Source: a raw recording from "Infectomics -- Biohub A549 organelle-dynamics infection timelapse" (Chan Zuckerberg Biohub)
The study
Live A549 human lung adenocarcinoma cells carrying a fluorescent organelle reporter were filmed on Mantis, a label-free and light-sheet microscope, as uninfected controls or after adding dengue or Zika virus (MOI 5).

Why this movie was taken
It is one dengue field (MOI 5) of a collection made to follow organelles during infection; it was not chosen for what it shows. Top panel: fluorescence, green = SEC61B (endoplasmic reticulum), magenta = mCherry viral infection sensor. From general knowledge, not the record, such sensors are anchored in the ER and move into the nucleus once cut by the viral protease. Bottom panel: label-free phase of the same field, one plane. 0.170 µm per pixel; 50 frames, 30 min apart, 4 to 28.5 h after infection (taking the archive's 'hours post perturbation' as the first frame). Frames 3, 20 and 43-45 are empty (black). Fluorescence is a projection that may not span the cells' depth, shown at fixed contrast with gamma 0.7; the brightest parts can saturate. Bleaching, drift and focus are uncorrected. Fields of one well can overlap.

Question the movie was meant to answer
Do the sensor's location, the ER signal and cell shape change over these hours with dengue virus, and if so when and in which cells?

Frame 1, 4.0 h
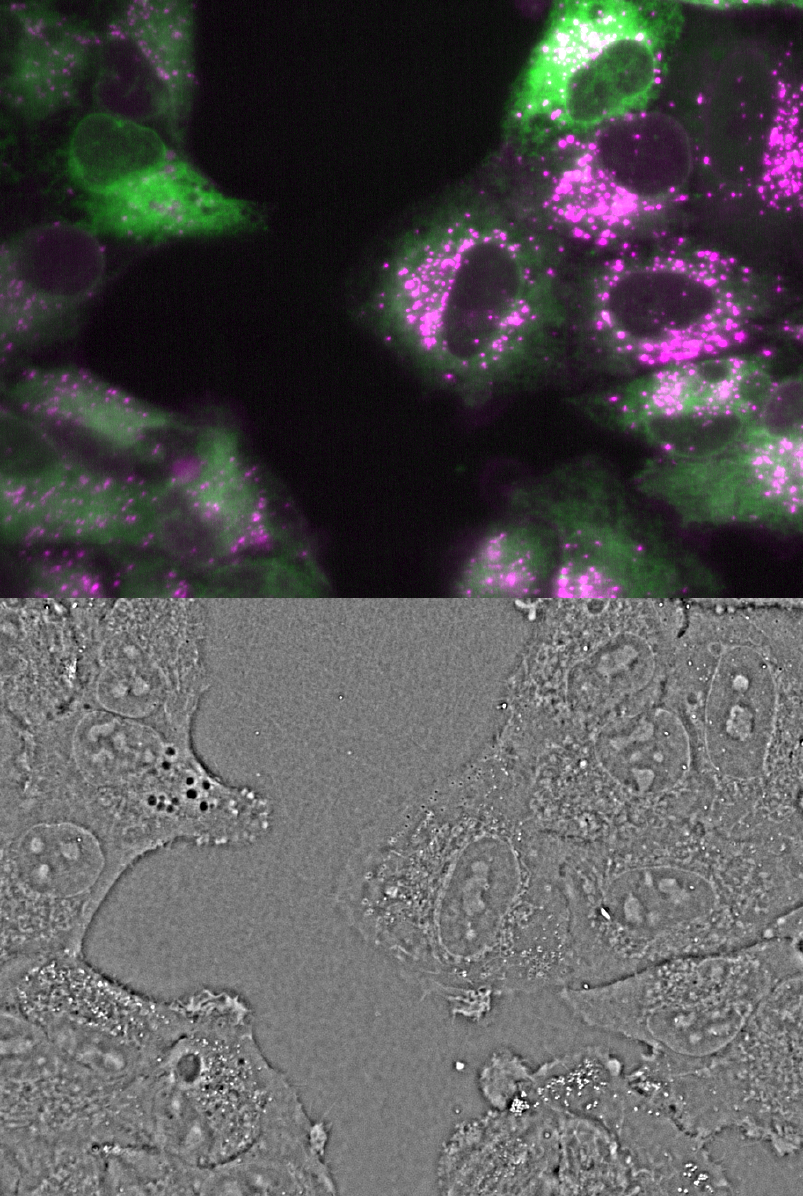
These A549 lung epithelial cells are being challenged with dengue, a virus that depends on the endoplasmic reticulum. From other work, dengue enters by endocytosis, its RNA is translated at the ER into one membrane-spanning polyprotein, and the viral protease NS2B-NS3 helps cut that up before replication compartments form in remodelled ER membrane. SEC61B, part of the translocon that threads proteins into the ER, marks that membrane here. The mCherry sensor should enter the nucleus once the protease cuts it, so each cell can report its own infection.

At 4 h the cells look healthy: they lie flat on both sides of a cell-free gap, with smooth nuclear outlines, distinct nucleoli and ruffled free edges. SEC61B fills the cytoplasm and rims some nuclei, but its level differs widely between cells, probably from uneven reporter expression. The sensor has two pools: a faint one that follows the SEC61B network, which is the uncut sensor the protease can reach, and bright perinuclear puncta, probably lysosomes or autophagic bodies holding degradation-resistant mCherry, or aggregates. Uninfected cells show both pools, so the puncta are not a viral effect. Most clearly seen nuclei are no brighter than their cytoplasm, as in uninfected cells, so no cell shows clear protease activity yet. One cell bordering the gap already holds round vacuoles or droplets, which this early need not be viral.

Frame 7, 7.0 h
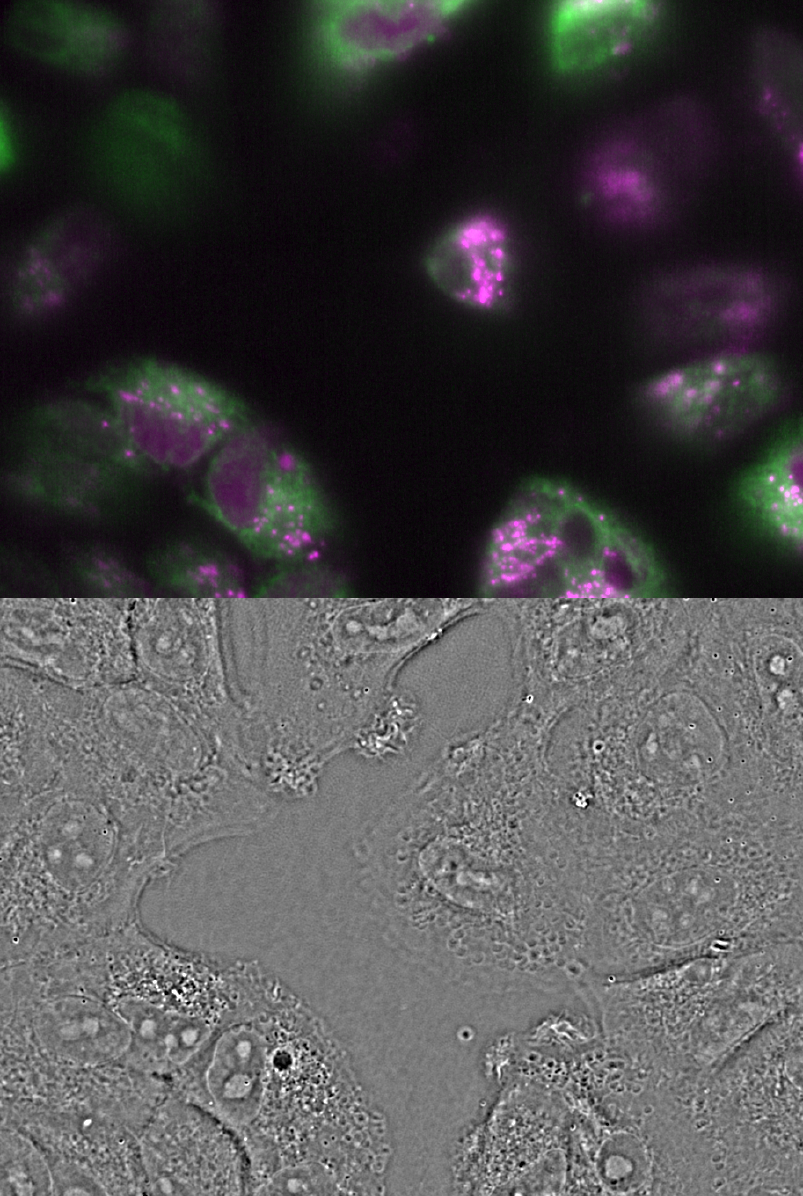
The A549 cells are still migrating and spreading, without visible cytopathic change. A newcomer with ruffled, probably actin-driven lamellipodia enters the gap and reaches the opposite cells by 7 h. The central cell's nucleus turns and indents while its mCherry puncta shift from surrounding it to one side; a neighbour's perinuclear ring likewise becomes lopsided, possibly through transport toward the microtubule-organising centre.

Two adjoining cells beside the gap are the first infection candidates: from 4.5 to 6.5 h, mCherry rises in their nuclei above the surrounding cytoplasm, while a directly adjoining nucleus stays darker than its own cytoplasm. In uninfected wells nuclei almost always remain darker than the cytoplasm, so simple leakage is a poor explanation and early sensor cleavage a better one, although the rise is still small and focus varies. One of them holds a large round body that coincides with an mCherry spot, favouring a degradative compartment. The vacuoles noted earlier in the gap-edge cell largely fade, so they were transient.

SEC61B keeps its reticular and nuclear-rim pattern through 6.5 h; the apparent shrinkage at 7 h is defocus, because phase shows the same cells still flat.

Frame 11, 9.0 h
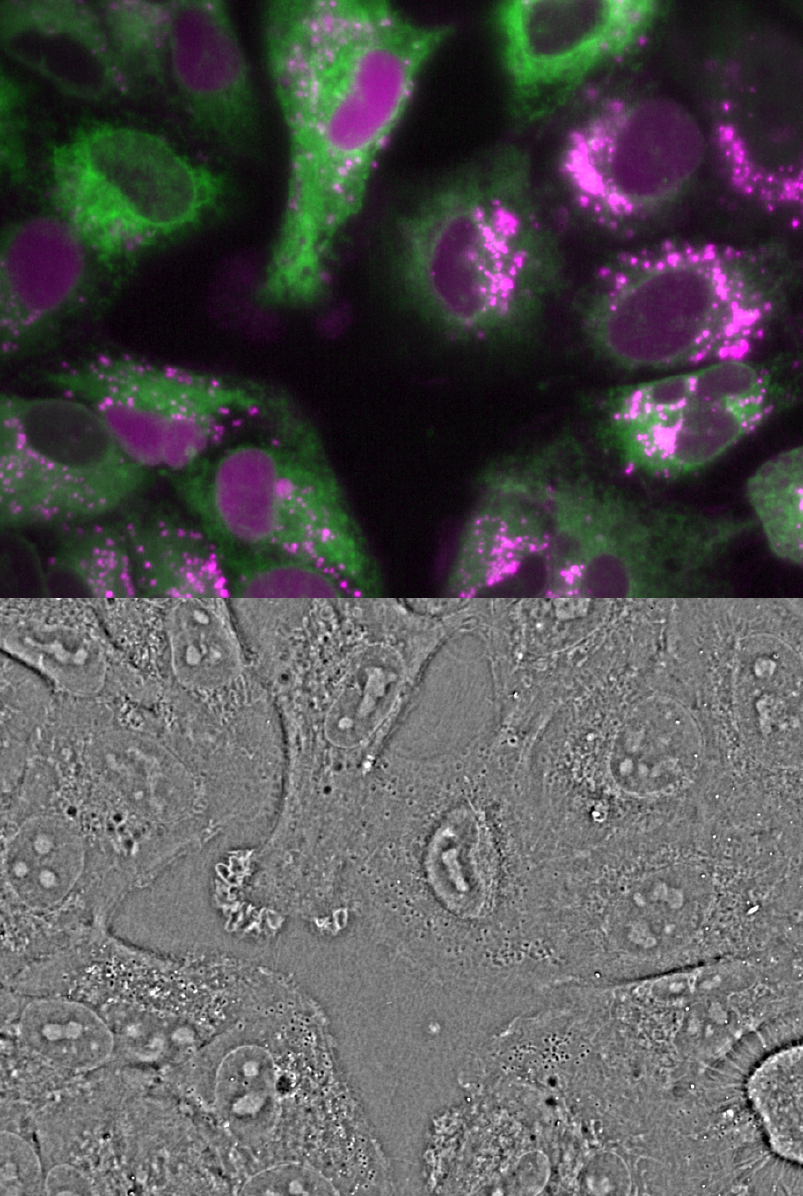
The A549 cells remain motile and healthy. The newcomer advances roughly 20 µm into the gap behind a ruffling lamellipodium, and its SEC61B-labelled ER stretches forward as a wedge but stops short of the ruffles, as expected where branched actin excludes organelles.

The viral protease is now probably active in many cells. The newcomer's nucleus holds the strongest diffuse mCherry and brightens at every half-hour step from 7.5 h, and several other nuclei, including the two earlier candidates, also exceed their cytoplasm, while a few neighbours stay dark. Returning focus exaggerates the rise but not this contrast within one frame. Meanwhile the faint mCherry that followed the SEC61B network thins out, which is what cutting the sensor off the ER should do; uninfected cells keep that network pool and dark nuclei at the same hours. The two candidates were among the first nuclei to rise, but with a response this widespread, and the newcomer out of view earlier, they need not be the first infected.

The central cell's puncta nestle in its nuclear indentation, supporting clustering near the microtubule-organising centre.

At the right margin, a cell rounds up within the last half hour, leaving retraction fibres, and its nuclear mCherry is no longer distinct. This is probably mitotic entry with nuclear envelope breakdown rather than viral killing.

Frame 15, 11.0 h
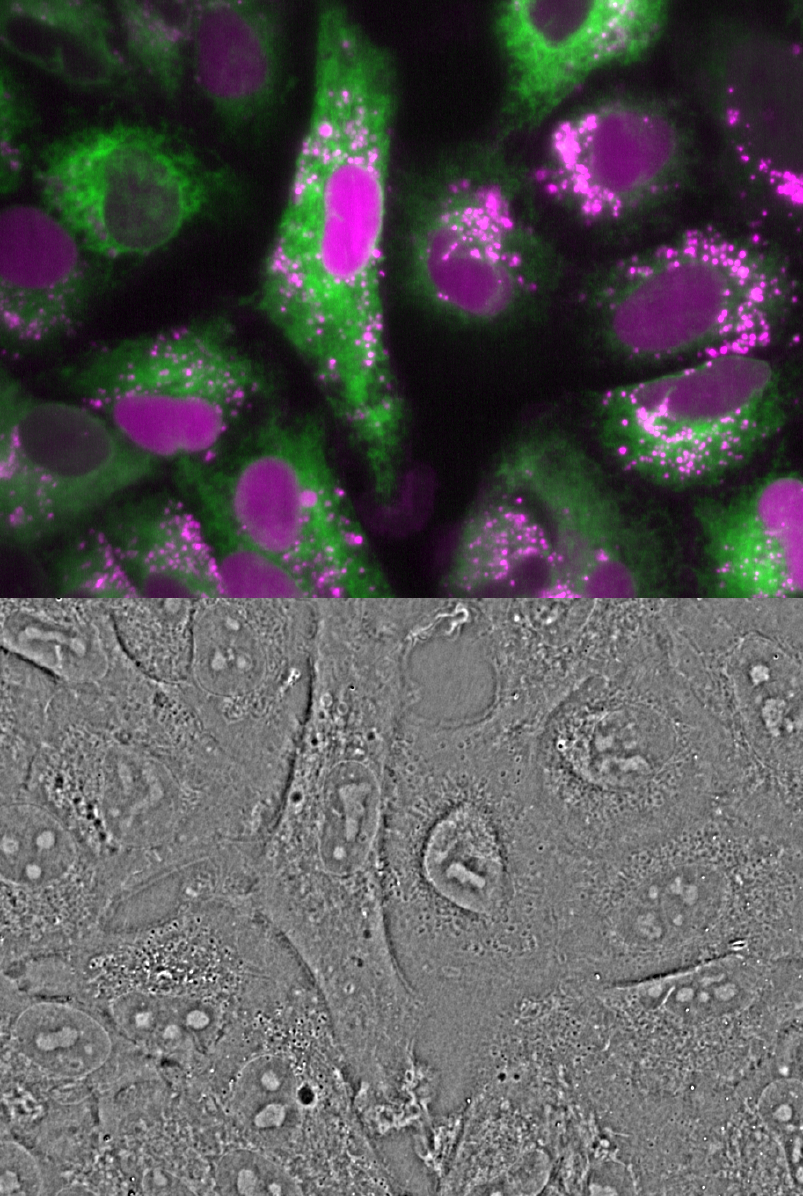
The newcomer is now the clearest infected cell. Its nuclear mCherry climbs at each half-hour step, nearing saturation by 11 h, while a SEC61B-bright neighbour's nucleus stays dim, so a field-wide focus change cannot explain it. Accumulating sensor fragment cleaved by NS2B-NS3 fits best, because in uninfected wells even sensor-rich cells keep nuclei darker than their cytoplasm. Its puncta also become more conspicuous, so high sensor expression may help make it the brightest. Faint mCherry in its ER-free ruffles suggests a soluble, non-ER pool. The two earlier candidates brighten steadily but less. Even the dim SEC61B-bright neighbour's nucleus has come to exceed its own cytoplasm slightly, so low expression may hide cleavage there.

The newcomer remains vigorous: its lamellipodium swings from one side of the gap to the other, and its nucleus and still-reticular ER follow into the narrow channel, so signal gain precedes any visible cytopathic change.

The rounded cell has flattened again by 9.5 h, with mCherry back in a nucleus, and by 10 h its nuclear signal forms two adjoining lobes. This supports mitosis over death, though no division plane was seen. In the central cell, nuclear indentation and puncta rotate together, consistent with a shared centrosomal anchor.

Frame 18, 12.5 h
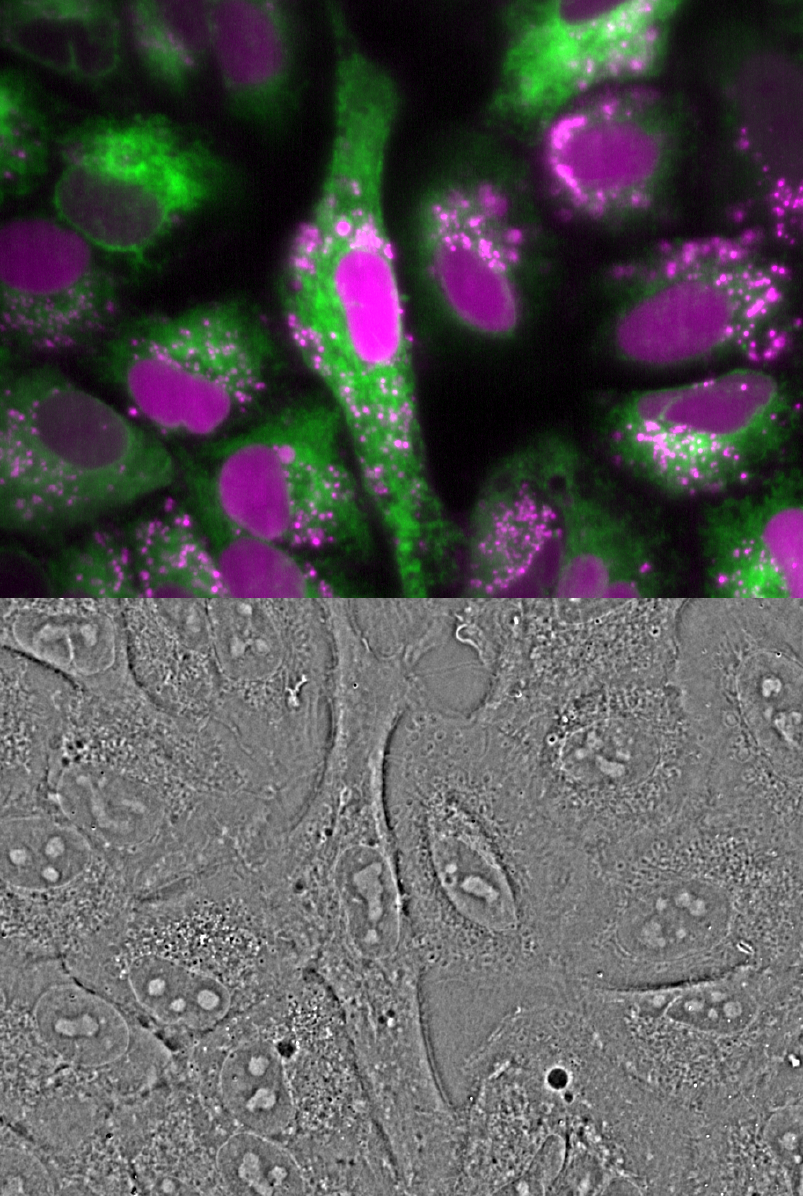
The newcomer keeps migrating normally while carrying the field's strongest infection signal. Its nucleus moves about 12 µm along the gap in 1.5 h, its front leaves view and its rear narrows into a tail, so any protease activity has not yet stopped polarised movement. Its nuclear mCherry is now saturated, hiding further accumulation. Near the nucleus, some mCherry bodies appear as rings, suggesting enlarged endolysosomal or autophagic compartments with labelled rims, though not specifically a viral structure.

Sensor cleavage spreads across the field at different rates. The central cell's nucleus brightens strongly, the two early candidates only a little more, and the ER-like mCherry pool has fallen to about half its 4 h level relative to SEC61B, whereas it holds steady in uninfected cells. The central cell's nucleus also elongates and loses its indentation while its puncta remain capping one end, so clustering does not require the indentation.

In the dim-nucleus, SEC61B-bright neighbour, ER concentrates on one side as the nucleus shifts to the other. That nucleus now holds about twice the mCherry of its own cytoplasm, so the cell is probably infected but poor in sensor. Repolarisation could explain the ER shift, but other flavivirus work shows infected cells gathering ER beside the nucleus into main replication compartments (PMC10754076), so dengue remodelling is equally open. No cell rounds up or dies.

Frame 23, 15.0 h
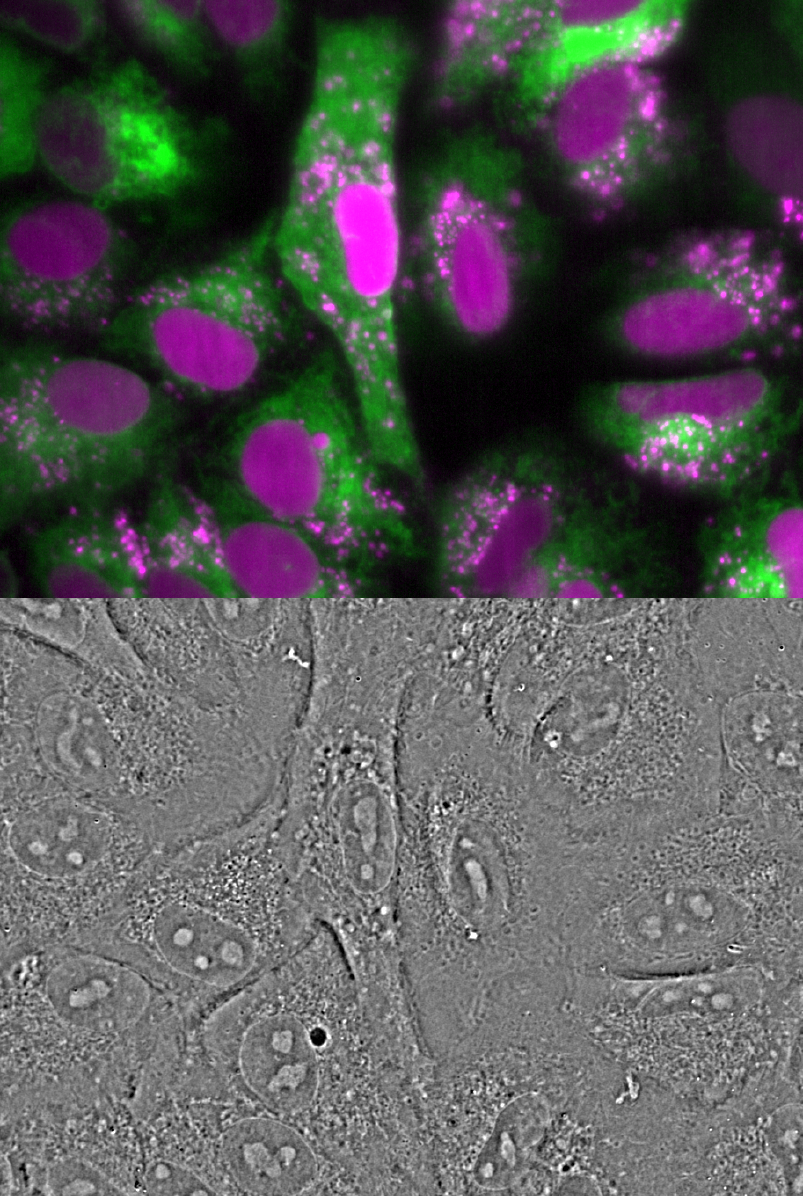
The newcomer reverses its polarity while keeping a saturated nuclear mCherry signal, so whatever drives that signal has still not disabled migration. After 13 h its former tail broadens into a wide, SEC61B-filled front, its old leading process shortens and tapers, and its nucleus travels back roughly 10 µm. mCherry bodies collect on the new leading side of the nucleus, where phase shows enlarged vesicles. This fits endolysosomes repositioning with the microtubule-organising centre, and is not evidence of replication compartments. Its SEC61B looks smoother, but without discrete ER clumps; thickness or focus could explain that.

Sensor cleavage now reaches a late cell. The dark nucleus beside the two early candidates, until recently no brighter than its cytoplasm, brightens stepwise from 13 to 15 h while its cytoplasmic mCherry falls. The early candidates stay level over the same hours, so focus cannot explain it; delayed infection, or slower build-up of protease, would. Across the field the ER-like mCherry pool keeps thinning, as it does not in uninfected wells.

The low-sensor SEC61B-bright neighbour's ER gathers into a compact juxtanuclear mass, while its nucleus holds about three times the mCherry of its cytoplasm. A viral ER cluster is therefore plausible, though position alone cannot prove it.

Elsewhere, spreading lamellae cover the remaining bare patches, and one early candidate's nuclear indentation smooths out. No cell rounds up or dies.

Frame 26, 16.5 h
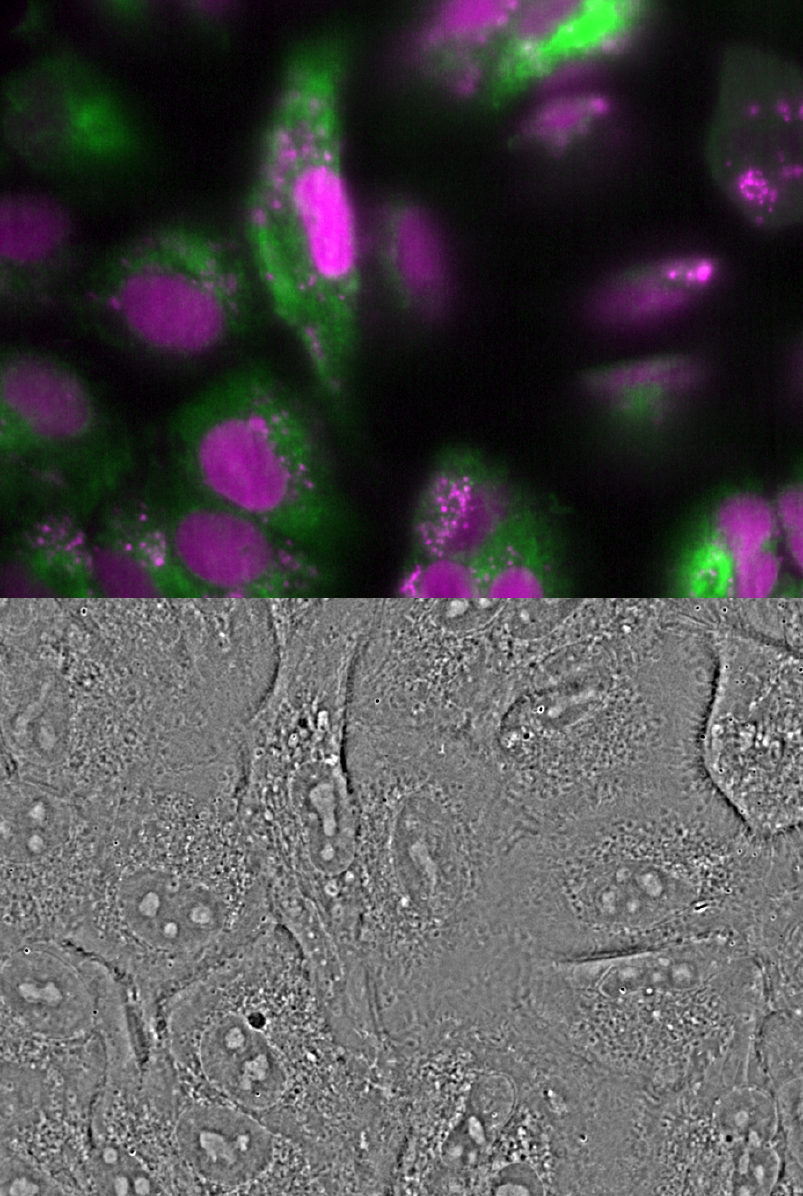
The clearest new event is at the right margin, where a cell is probably entering mitosis. At 16.0 h it still has a nucleus with a distinct nucleolus; by 16.5 h its edge is contracted and fringed with retraction fibres. No nuclear outline remains, and diffuse mCherry and SEC61B fill the cell around clumped puncta. Nuclear envelope breakdown releasing soluble mCherry into the cytoplasm would explain this, and the smooth, intact cell margin argues against lysis. Chromosomes are not resolved, so early cytopathic rounding remains possible.

The newcomer stays elongated, but its nucleus advances only slightly relative to its neighbours, so its return migration has slowed. Its ER remains continuous, without clear clumps, and its mCherry-filled vesicles still lie mainly ahead of the nucleus.

No nucleus shows a convincing further rise: the late-starting nucleus holds the level it reached at 15 h until 16.0 h, and its course after that cannot be read. The widespread dimming at 16.5 h is mostly defocus, since phase shows flat cells with intact nuclei and nucleoli, rather than loss of ER or sensor.

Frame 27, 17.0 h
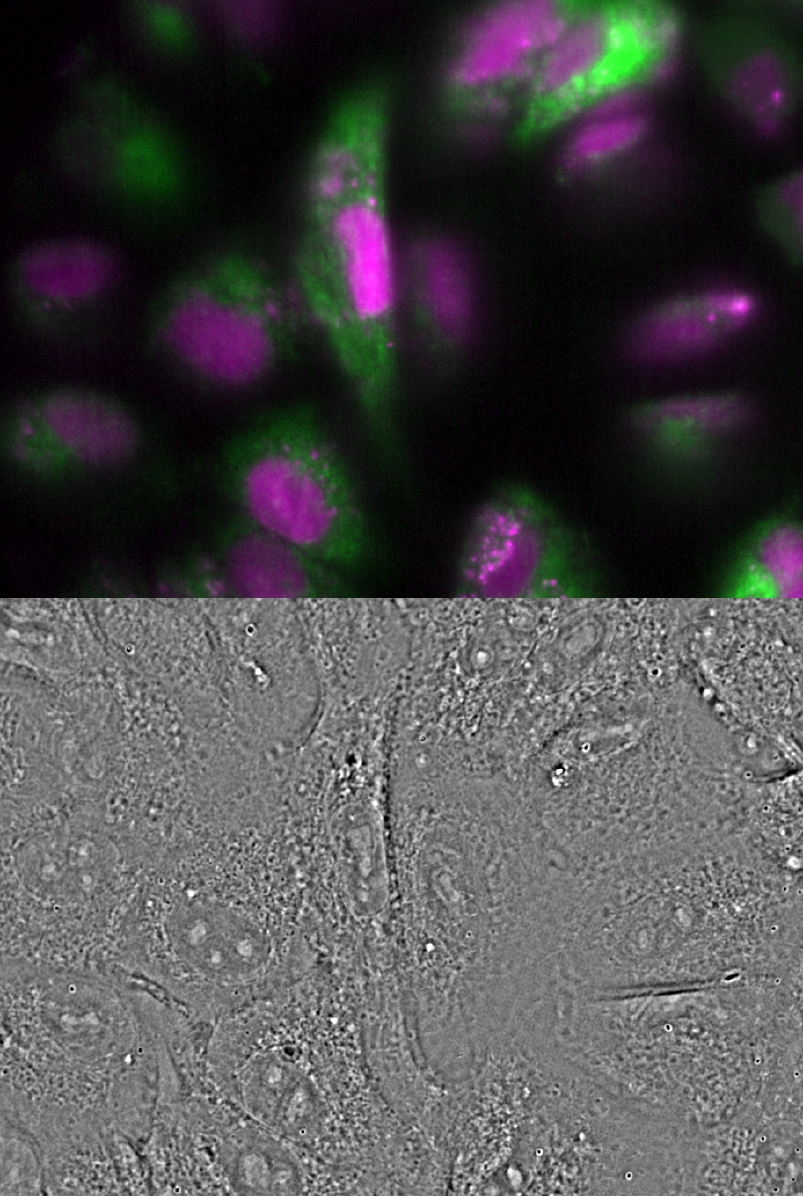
The cell at the right margin now appears to be leaving mitosis. Where one contracted cell held diffuse mCherry at 16.5 h, two nucleus-like mCherry patches lie on either side of a dark cell border at 17.0 h. This would fit two daughters rebuilding their nuclear envelopes and re-importing the soluble mCherry released when the envelope broke down. It strengthens mitosis over cytopathic rounding, and suggests that nuclear mCherry here need not mean fresh cleavage: it can be old fragment taken back in. The furrow and chromosomes were not seen, and the second patch is cut by the field edge, so a neighbouring cell is not excluded.

The newcomer has essentially stopped: its nucleus shifts with its neighbours, which is stage drift rather than migration. Its nucleus stays saturated, its ER still fills both tapered ends, and swollen mCherry vesicles persist beyond one nuclear pole. No other nucleus brightens convincingly; fewer, softer puncta in several cells reflect focus. No ER collapse or death is visible.

